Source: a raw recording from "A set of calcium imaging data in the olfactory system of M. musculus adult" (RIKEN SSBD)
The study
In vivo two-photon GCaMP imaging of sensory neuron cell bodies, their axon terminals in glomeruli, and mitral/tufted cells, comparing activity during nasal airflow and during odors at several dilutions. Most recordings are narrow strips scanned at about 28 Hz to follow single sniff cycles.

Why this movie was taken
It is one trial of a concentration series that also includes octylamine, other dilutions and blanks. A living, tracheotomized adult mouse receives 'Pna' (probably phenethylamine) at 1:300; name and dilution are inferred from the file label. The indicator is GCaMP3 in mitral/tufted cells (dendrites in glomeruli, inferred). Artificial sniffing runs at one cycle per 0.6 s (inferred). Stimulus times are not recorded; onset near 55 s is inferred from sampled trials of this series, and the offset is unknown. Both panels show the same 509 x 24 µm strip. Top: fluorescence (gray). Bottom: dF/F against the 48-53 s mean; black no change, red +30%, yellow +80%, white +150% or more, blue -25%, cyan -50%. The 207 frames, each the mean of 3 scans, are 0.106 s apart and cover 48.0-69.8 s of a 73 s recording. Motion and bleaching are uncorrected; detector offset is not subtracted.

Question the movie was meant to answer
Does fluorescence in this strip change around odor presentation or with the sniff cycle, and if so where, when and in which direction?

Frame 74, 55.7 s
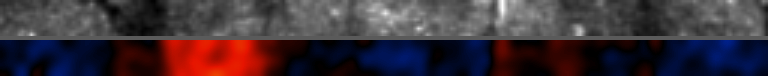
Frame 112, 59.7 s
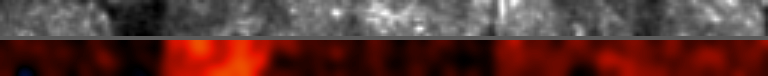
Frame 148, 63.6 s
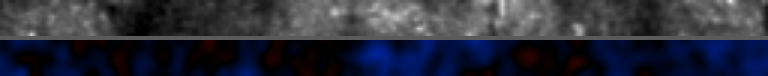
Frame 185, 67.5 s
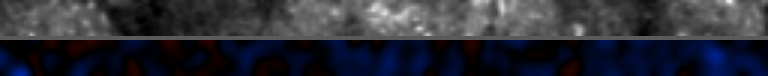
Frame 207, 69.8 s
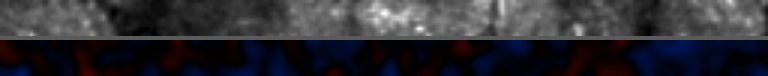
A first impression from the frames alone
Offset burst in tufts that the odor itself drove only weakly. Seen: as the strong glomerulus collapses, the far end rises to about +37% at 61.4 s. This is roughly twice its usual odor-period peak. By 61.7 s it is the most active tissue in the strip. Smaller rises follow at 62.0 and 62.6 s, and it is near baseline by 62.9 s. The earlier notes report that a blank of the same strip lacks the burst and the 1:8100 trial repeats it. Inference: release from interneuron inhibition would leave these tufts briefly over-responsive to airflow or residual odor. Falling concentration could also relieve receptor block or depolarization block in the sensory neurons, giving an input with the same time course. A third option is an off-responding receptor population. The decay over about three sniffs suggests a process that is re-read by each inhalation, not one single rebound spike volley.

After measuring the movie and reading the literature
Brain smell patch brightens when odor stops
In one mouse's smell-processing brain area, a patch that responds only weakly to an amine odor brightens to about twice its usual peak on the breath when the odor starts to leave, then fades within two to three breaths; why is not known.

The cause cannot be tested here: there is no sensory-terminal movie of this strip, no concentration trace, no drug and no stopped airflow. Two possible checks of the circuit idea went against its simplest form.

What is seen is firm for this strip. At odor offset the far end of the main trial rises from about 16% per sniff to 34-38% at 61.45 s, while the strong glomerulus is at 22% and falling. In R2, 4 of 4 odor trials show this (excess 11-30 points) and 0 of 1 blanks (2.0); 100 other sniffs never exceeded 7.1. R1 shows it in 2 of 4, Pna only. In the one trial with odor a sniff later, the burst is a sniff later. All come from one mouse.

The first reader's place, size and time are right. The three-sniff decay is too strong: only two sniffs exceed the ordinary airflow modulation of R2 (29.6 and 14.4 against 9.5 +/- 1.5). Because this patch follows airflow anyway, sniff-shaped peaks do not prove that the process is re-read by each inhalation. Residual odor or slow indicator decay may contribute.

Could processing have made it? Averaging three scans (0.106 s) can blunt peaks but not create a rise spanning several frames. The 4 µm blur cannot spread a signal over more than 100 µm. The fixed 48-53 s baseline cannot make a sniff-long jump, though slow drift (R2 sinks in the blank) offsets levels; comparison with preceding sniffs removes most of this. The excerpt omits the first 48 s and the last 3 s, so earlier switching events are unseen. The narrow strip hides neighbours above and below. Lateral motion is small; focus change is unlikely but not excluded.

Release from inhibition is favoured weakly (40%). R2 dips on the first odor sniff in 3 of 4 trials. But burst size runs opposite to this dip and to activity lost in imaged neighbours (both -0.8, p 0.2, n = 4). Sensory-neuron relief needs hysteresis, as there is no onset burst in R2. A delivery event stays open: the blank's R2 onset sniff slightly exceeds the null maximum (7.9 against 7.1), and one blank cannot test residue in an odor line.

OFF responses in mitral/tufted glomeruli are known: PMC13066794 is nearest, with on-plus-off glomeruli in PMC8474650. The source paper was not found. Only the odor-dependent, dilution-insensitive size is left as possibly new, from single trials.

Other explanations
Sensory-neuron origin (relief of receptor antagonism or inhibition, or of depolarization block), about 27%. For: burst sits on a sniff with partly reduced odor (G 22%). Against: odor also rises through partial levels (G 30% on the first sniff), yet R2 shows no onset burst in 4 of 4 odor trials (onset-sniff excess 0.1, 1.0, -6.0, -8.3; for Oca 2700 the listed sniff windows begin at its later odor), so hysteresis is needed; block should favour the stronger Pna, but 1:8100 gives the larger burst. Needed test: the same glomeruli in sensory terminals; not available.
Delivery event (contaminant or residual odor pulse, flow transient), about 25%. For: stimulus and flow unrecorded; burst not smaller at the higher Pna dilution; the blank's R2 onset sniff is just above the null maximum (7.9 against 7.1), so this patch may sense switching. Against: 0 of 1 blanks at offset, other airflow-modulated regions silent. One blank cannot test residue in the odor line. Needed test: photoionization detector; not available.
Dedicated off-responding sensory population, about 5%: no direct support.
Imaging artefact, about 3-5%: lateral shift no more than 0.4 displayed px in the Pna trials during burst, 0.2 in the main trial, similar to jitter. A z shift cannot be excluded outright but would have to hit one end at odor offset in 4 of 4 trials.

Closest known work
Nearest: PMC13066794 (opened): two-photon GCaMP6f imaging of mitral/tufted glomerular dendrites in mice, OFF responses in ensembles largely distinct from and anticorrelated with ON; proposes release of odor-evoked inhibition. Same: M/T glomerular OFF response. Differs: passages read do not describe size against dilution or sniff-by-sniff decay under artificial sniffing. 
PMC8474650 (opened): 28 of 500 output glomerular measurements had on and off responses, 2 of 500 an off response; complex dynamics not seen in the input. Same: on+off glomerulus. Differs: no sniff-cycle analysis in passages read. 
PMC6397952 (opened): M/T cells selective for concentration decrements between sniffs. Differs: spikes, concentration steps. 
PMC3578271 (opened): OFF juxtaglomerular neurons timed to odor offset. Differs: cell type. 
PMC7335155 (opened): inhibition and antagonism in sensory neurons; no offset burst in passages found. PMC11908152 (opened): non-monotonic M/T glomeruli; no offset burst in passages found. PMC8059884 (opened): glutamate onto M/T dendrites, slow returns after offset; no OFF burst in passages found. 
PMC4219419 (opened): M/T cell odor responses; no offset burst in passages found. PMC6597857 (opened): inhalation-linked dynamics; no match for offset or rebound. PMC9352350 (opened): sensory tuning maps; no offset burst in passages found. 
Left as new: only the detail that R2's burst is larger with the weaker Pna and with Pna than octylamine, from one trial each.

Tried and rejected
Gray-panel dF/F was computed but not used for sizes: the display's black level is subtracted and inflates it. A first registration run failed on a software argument and was rerun. Scaling of the burst with neighbour loss and with first-sniff suppression: both came out opposite to simple release, n = 4. Symmetric non-monotonic concentration curve: no onset burst. Clock-time artefact: rejected by one trial, Oca 2700. 'Decay over three sniffs': reduced to two sniffs above ordinary airflow amplitude in R2. R1 as a general responder: rejected for octylamine (excess 5.6 and 1.9, null maximum 6.1). The z values in a check rest on six sniffs each and are replaced by the 100-sniff null. Pixel maps: burst correlates across trials 0.62-0.85, and with the Pna odor map 0.56-0.71, but with the Oca 2700 odor map -0.20, so burst and odor response do not share the same pixels in octylamine.

